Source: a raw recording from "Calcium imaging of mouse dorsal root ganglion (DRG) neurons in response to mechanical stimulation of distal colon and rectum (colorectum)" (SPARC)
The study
The authors remove mouse colorectum with its spinal nerves and dorsal root ganglia (DRG, T12 to S1), keep them alive in warm Krebs solution, and image DRG neurons while the colorectum is stimulated by distension, mucosal shear or chemicals. The aim is to characterise the chemosensitivity of colorectal afferents and locate them among the ganglia.

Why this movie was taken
It is one of many recordings, one ganglion and stimulus each. This is the L5 DRG of a 20-week male, zymosan group (not explained in the record). The file name suggests graded distension (15 to 60 mmHg); onset times are not recorded. VGLUT2 neurons express GCaMP6f (brighter when calcium rises); only a small share of a ganglion's neurons serve the colon. Widefield. Top: fluorescence as deposited, reduced in size. Bottom: same field, aligned, showing each spot's rise over its baseline relative to its surroundings (black none, white 4%), lightly smoothed; it hides field-wide changes, and focus shifts, movement, debris or dust can light it up. 175 frames over about 35 s (timing inferred from this mouse's other recordings), one kept in 12, so brief events can be missed. Scale unknown. Not chosen for content; may be uneventful.

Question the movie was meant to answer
Do any neurons in this ganglion change fluorescence during the recording, and if so, which, when and for how long?

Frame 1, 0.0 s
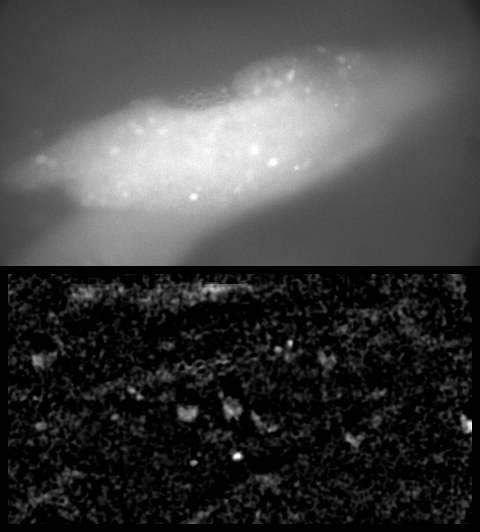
The L5 dorsal root ganglion houses the cell bodies of sensory neurons, each sending one axon branch to the periphery and another to the spinal cord. Stretch of the colorectum opens mechanosensitive channels in afferent endings. The resulting spikes can reach the soma, where voltage-gated calcium channels admit calcium and GCaMP6f brightens. L5 largely serves the hindlimb: in a related GCaMP6f study of mouse L5 to S1 ganglia, only 0.9% of 791 colorectal afferents lay in L5, most being in L6 (PMC6513768). Few responders, or none, would be expected. Distension, if the file name is right, tests whether any L5 neuron is driven.

The ganglion is a glowing, tapered mass continuous with paler nerve or root tissue, its glow probably pooled from out-of-focus neurons. Only scattered somata stand out. The brightest exceed their baseline only slightly, by about 1.5%, so their glow mostly reflects strong expression or high resting calcium rather than a burst of firing.

One dim soma near the margin is clearly above its baseline already, by about 3.5%, with weaker elevations in the bright soma beside it and in a few cells elsewhere, including the raised lobe. These neurons may have been active before recording began, or may simply dim later through bleaching or focus change. The broader patches are larger than somata, and signal also lies outside the ganglion, so neither is good evidence of neuronal firing.

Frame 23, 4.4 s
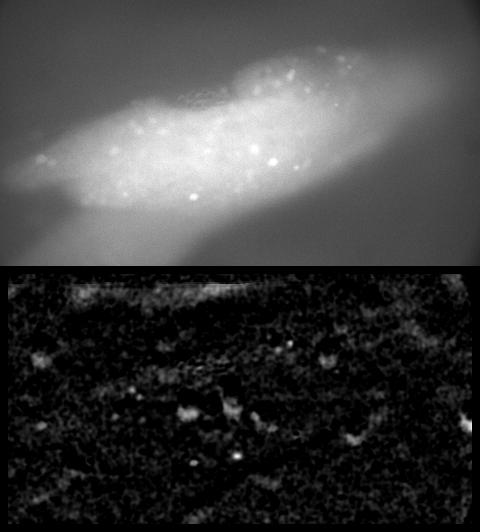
No L5 neuron shows a new calcium rise in this interval. The same few somata stay above baseline throughout: the dim cell near the margin, if anything a little weaker by 4.4 s, its bright neighbour, and the small pair in the raised lobe. None shows a sharp onset followed by decay.

That steadiness matters because GCaMP6f, in other neurons, typically loses the signal from a brief burst within a second or so. Elevation lasting over four seconds would therefore need sustained firing or slowly cleared calcium. A slow drift in brightness, through bleaching or focus, would look the same, and only a later fall or return could help separate them.

The broad patches persist as well, both within the ganglion and beyond it, which favours a slow optical difference for them over neuronal activity. If distension has begun, it has not visibly recruited any additional soma here; with no onset time, this may simply be the unstimulated state.

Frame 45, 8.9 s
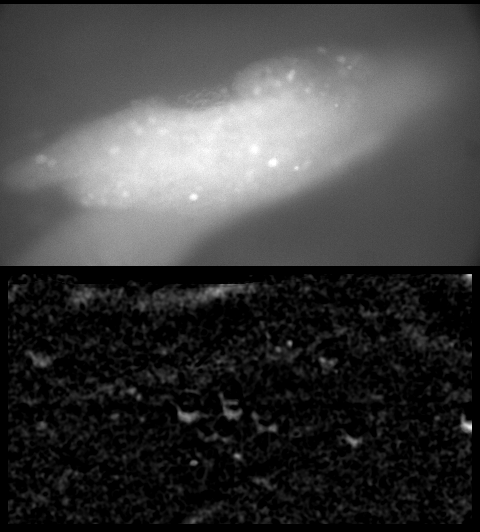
The dim soma near the margin is losing its excess calcium signal. It had already slipped a little while the tissue lay still, its fall steepens after about 7 s, and by 8.9 s roughly half of the starting excess remains. The decline is smooth, and its bright neighbour changes much less, so uniform bleaching or a shared focus drift would not easily explain it. In other recordings of this ganglion no soma stands out at that place, so it is not a steadily glowing cell. The neuron was probably active at or before the start and is now clearing calcium by extrusion and uptake into stores. GCaMP6f in DRG somata usually recovers within 1 to 2 s (PMC6513768), so a fall this slow suggests firing that winds down or a heavy calcium load. Local defocus remains possible.

The ganglion makes its first abrupt shift at about 5 s. Distension and shear recordings of this same ganglion also move at about 5 s, so the shift probably marks the stimulus reaching the colorectum. The dim soma was elevated before it, so this stimulus is unlikely to have started its signal, and no neuron shows a clear rise at the step.

The pair in the raised lobe and a few other somata weaken slightly, which could be slow optical drift. The broad patches become cup-shaped as the tissue shifts, which fits fixed dust or shading.

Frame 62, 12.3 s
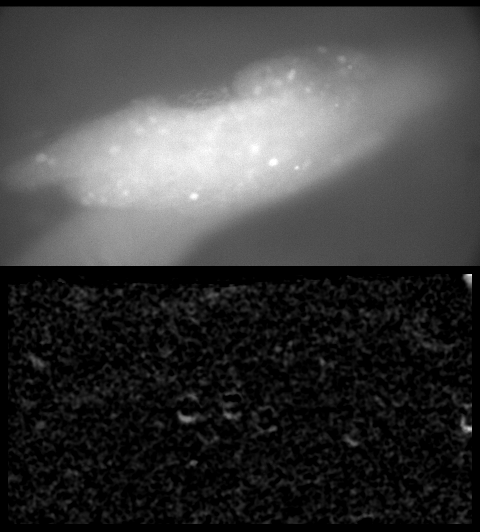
The excess signal in the L5 somata is settling toward baseline, and no neuron shows a convincing new calcium rise. The dim soma near the margin continues its smooth decline, with about a fifth of its starting excess left by 12.3 s, close to the noise. Its bright neighbour keeps a faint elevation, while the pair in the raised lobe nearly disappears, mostly after about 11 s.

That late fade coincides with a second abrupt shift of the tissue, at about 11.4 s, and with rapid weakening of the signal outside the ganglion, so part of it is probably optical. The dim soma had lost most of its excess before this shift and shows no step at it, so slow calcium clearance remains the better reading for that cell.

At the same shift two small somata at the lower margin, near the narrow end, gain a little brightness while becoming sharper, which fits tissue moving into focus rather than firing. A blurred, soma-sized spot deeper in the ganglion also gains about 0.5% between 10 and 12 s, too weak and too close to the shift to assign.

The cup-shaped patches become partial rings, further supporting fixed dust or shading. The second shift comes 6.3 s after the first, as a second pressure step might; if so, it recruits no clearly identifiable soma, though neurons hidden in the diffuse glow cannot be excluded.

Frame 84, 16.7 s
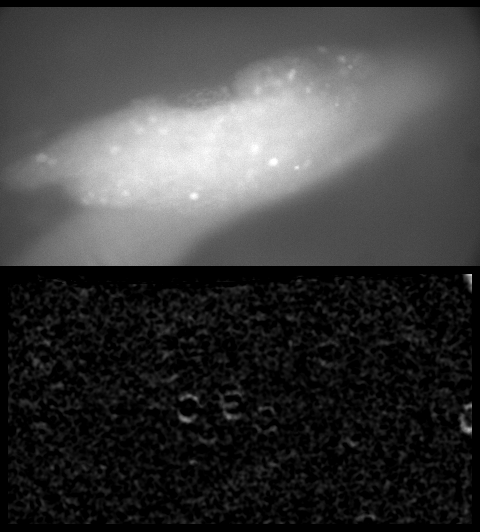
No L5 neuron shows a calcium rise between 12.3 and 16.7 s; the visible somata appear to be at rest, as far as GCaMP6f can report. The dim soma near the margin loses the last of its excess by about 14 to 15 s and stays at baseline. Its bright neighbour's faint remainder sinks further, and the raised lobe shows nothing that outlasts the flicker between frames. The small gains at 11 to 12 s, in the two lower-margin somata and in the blurred spot deeper in the ganglion, do not grow; the spot slips back slightly.

The tissue lies still throughout, so this interval is a good test of the quiet state. The brightest somata hold their glow, which more likely reflects indicator level or steady resting calcium than firing. The rings, including one beyond the ganglion, persist with little change, as fixed dust or shading would.

Pelvic muscular afferents are known to adapt slowly to maintained distension (PMC6288476), so a strongly driven soma should show a rise lasting seconds. None does. If the two earlier shifts marked pressure steps, this fits an L5 ganglion with few colonic neurons, and the few L5 colorectal afferents found in related work all needed noxious pressure (PMC6513768).

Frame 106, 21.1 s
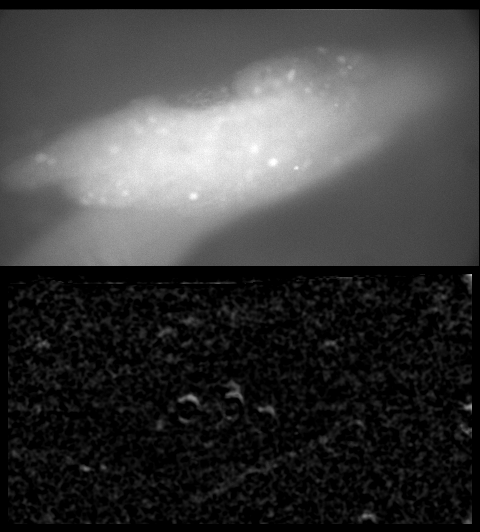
A blurred, soma-sized spot inside the ganglion brightens, and may be an L5 neuron firing below the focal plane. It gains about 0.7% of local brightness between 17.3 and 18.1 s, then falls back roughly halfway by 20 s. The rise meets a third abrupt shift of the tissue, at about 17.8 s, so onset alone proves nothing. The fall follows while the tissue lies still, which is more like calcium being cleared than like displacement.

The two small somata at the lower margin, near the narrow end, step up again at the same shift and then hold without decay. They are sharper than at the start, and a faint line along the ganglion's edge strengthens at the same steps. The pair also steps up at the matching shifts in another distension recording of this ganglion, so movement into focus explains it more simply than firing. The rings become one-sided arcs. The earlier dim soma does not recover its excess signal.

The shifts at about 5, 11.4 and 17.8 s are evenly spaced, and that second recording shifts at almost the same times. Related experiments used pressure steps of 15, 30, 45 and 60 mmHg (PMC6513768), so the distending colorectum probably tugs the ganglion through its nerves, and the shifts probably mark pressure steps.

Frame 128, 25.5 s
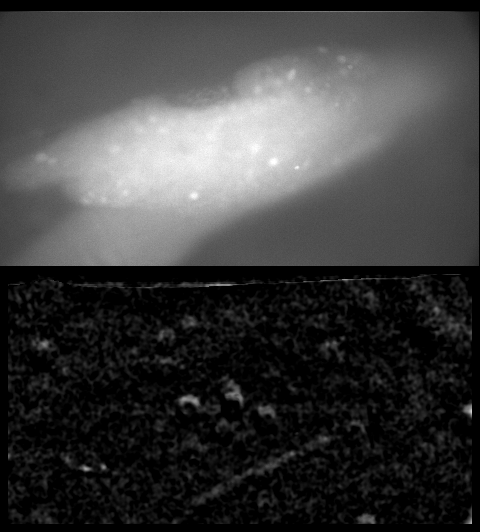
The blurred spot inside the ganglion brightens again and now looks like a neuron with a real calcium rise. It climbs by about 0.7% of local brightness between 21 and 22 s, stays high until about 24.3 s, then declines over more than a second and is back near its earlier low by 25.5 s. The tissue is motionless from 18 to 24 s, nothing comparable changes around the spot, and it keeps its place in the tissue. A soma lying out of focus, firing for a few seconds and then clearing calcium, would look like this. Its small size of change is expected when most of the light comes from other depths. The rise does not fall on a tissue shift, so distension cannot be named as its cause; spontaneous firing is equally possible.

The two small somata at the lower margin become slightly stronger at a fourth shift, at about 24.2 s. The line along the ganglion's lower edge strengthens at that step, diffuse patches grow beyond the tissue, and several somata dim or soften while the pair sharpens. A tilt or focus change therefore explains the pair, and the case for firing in it weakens further.

Four shifts, about 6.4 s apart, match the four pressure levels in the file's likely protocol, though the pressure itself was not recorded.

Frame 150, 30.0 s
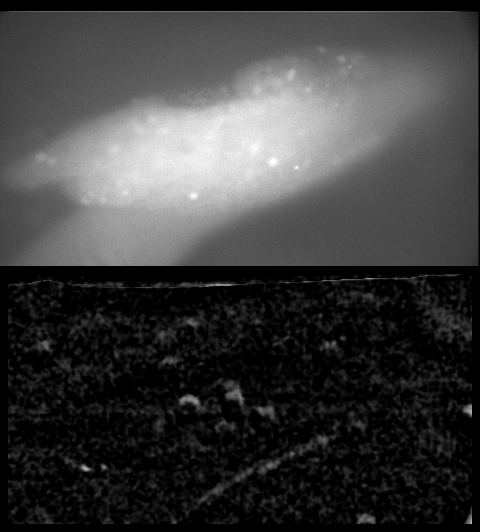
The blurred spot inside the ganglion shows another separate calcium-like rise. It settles close to its resting level by about 28 s, jumps by about 0.7% of local brightness between 28.0 and 28.8 s, and is already fading by 30.0 s. The tissue does not shift at that moment and no neighbouring soma rises with it, so movement is a poor explanation. A fast onset with decay over a second or two is how GCaMP6f in a DRG soma reports a brief burst. In DRG somata the signal usually returns to baseline within 1 to 2 s (PMC6513768). The rise comes about 4 s after the last tissue shift, so it is not locked to a presumed pressure step; spontaneous firing, or firing late in a distension, would both fit.

The two small somata at the lower margin, near the narrow end, keep their weak elevation with only flicker. The line along the ganglion's lower edge, which contains no distinct soma, persists just as steadily, as do the arcs and the patches beyond the tissue. Tissue that moved and then stayed displaced explains all of these together.

The raised lobe stays close to the noise, and the bright somata show no rise.

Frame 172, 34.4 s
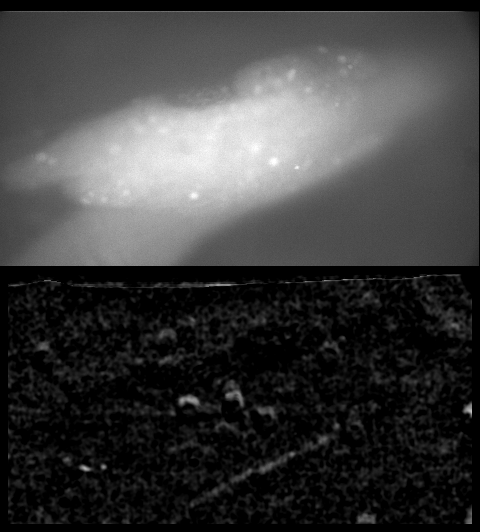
The blurred spot inside the ganglion finishes its last clear rise and goes quiet. It returns close to its resting level by about 31 s, shows a possible faint bump near 31.4 s that barely clears the noise, and stays low to 34.4 s. That return completes a rise and fall of about 3 s in tissue that hardly moves, which supports a real calcium transient in an out-of-focus neuron.

No other L5 neuron shows a new calcium rise. The two small somata at the lower margin stay weakly elevated with only flicker and no clear decay, and the line along the ganglion's edge and the arcs stay with them, so residual displacement still explains the pair most simply. The raised lobe stays close to the noise.

Over the whole recording, then, one deep spot is a probable active neuron and the early-fading dim soma is a possible one. Neither is tied securely to distension. The dim soma was elevated before the first tissue shift, and only some of the spot's rises fall on shifts. Few colonic afferents in L5 would fit, but the lack of a recorded stimulus trace, brief events between kept frames and neurons hidden in the glow leave room for more.

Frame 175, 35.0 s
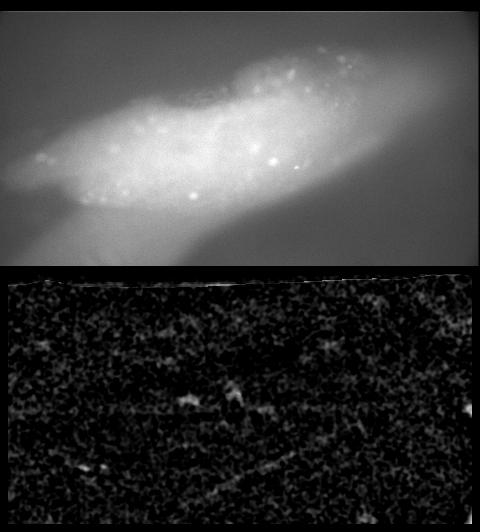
No L5 neuron shows a calcium rise in the last 0.6 s. The blurred spot inside the ganglion stays low, and the dim soma remains at baseline. The two small somata at the lower margin look weaker at 35.0 s in the relative-change view, but their brightness against the surrounding tissue is unchanged and the tissue does not move. Noise rises across the whole field at the same step, as it also does at the very start, which fits lighter smoothing at the ends of the recording. The apparent weakening is therefore not calcium being cleared from the pair.

The bright somata keep their glow to the end. The answer for this ganglion is one probable active neuron, the deep spot, and one possible one, the soma that faded early, with the lower-margin pair best explained by displacement. Few colonic afferents in L5 would fit. Without a pressure trace, this shows neither that distension drove the two cells nor that it failed to drive others.

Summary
The L5 ganglion holds sensory neuron cell bodies. Stretch of the colorectum makes afferent endings fire, and spikes that reach the soma admit calcium and brighten GCaMP6f. During these 35 s most neurons look at rest, but one is probably active and another possibly so.

A blurred, soma-sized spot inside the ganglion rises at about 17.8, 21.7 and 28.6 s, by about 0.7% of local brightness each time, and falls between and after these rises. The last two rises come while the tissue is still, so an out-of-focus neuron firing in short bouts is the best reading. A dim soma near the lower margin starts above its baseline, has lost about half of its excess by 8.9 s and is at baseline by about 14 to 15 s. The brightest somata never rise clearly; they lose some contrast, largely as the tissue shifts. Two small somata at the lower margin, near the narrow end, brighten from about 5 s, with steps at later shifts, and sharpen as they do so. A line along the ganglion's edge strengthens at the same steps, so focus is the simpler cause. The arcs and patches that match no soma are probably optical.

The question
Partly answered. The deep spot changes on its own: it is raised from about 17.5 to 25 s with a dip near 20 s, and again from 28.2 to about 31 s; a weaker gain at 10 to 12 s is uncertain. The dim soma is elevated from the start until about 14 s, and its onset is missed. The lower-margin pair is raised to the end (35.0 s), most simply through displacement. Neither active cell can be tied firmly to distension. Tissue shifts at about 5.1, 11.4, 17.8 and 24.2 s probably mark pressure steps, but the dim soma was elevated before the first and only some of the spot's rises fall on a shift. Few colonic afferents in L5 would fit, since only 0.9% of 791 lumbosacral colorectal afferents lay there in related work (PMC6513768). Skipped frames and neurons hidden in the glow mean more responders cannot be excluded. Some bright somata reach the top of the displayed range, so a rise in their cores could be hidden in the fluorescence view.

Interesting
1. The dim soma loses its signal smoothly over about 14 s, with no step at the tissue shifts, and no soma stands out there in three other recordings of this ganglion. That points to recovery from earlier activity, spontaneous or evoked, more than to defocus. Confidence is moderate. Longer unstimulated baselines, focal stacks and a calcium-insensitive reference dye would test it.

2. The ganglion shifts in four steps about 6.4 s apart, then holds. Another distension recording of the same ganglion shifts at almost the same times, and shear recordings also move at about 5 s. The colorectum probably pulls on its nerves at each pressure step. The steps are clear, their cause inferred. A synchronised pressure recording, and repeats with the nerve slackened or cut, would confirm it.

3. The deep spot rises and falls repeatedly, twice without any movement. It may be a high-threshold colonic afferent firing during noxious distension, or a spontaneously active neuron of another target. That it changes is clear, its drive a guess. Refocusing on it, using every frame, and repeating the distension several times would distinguish these.

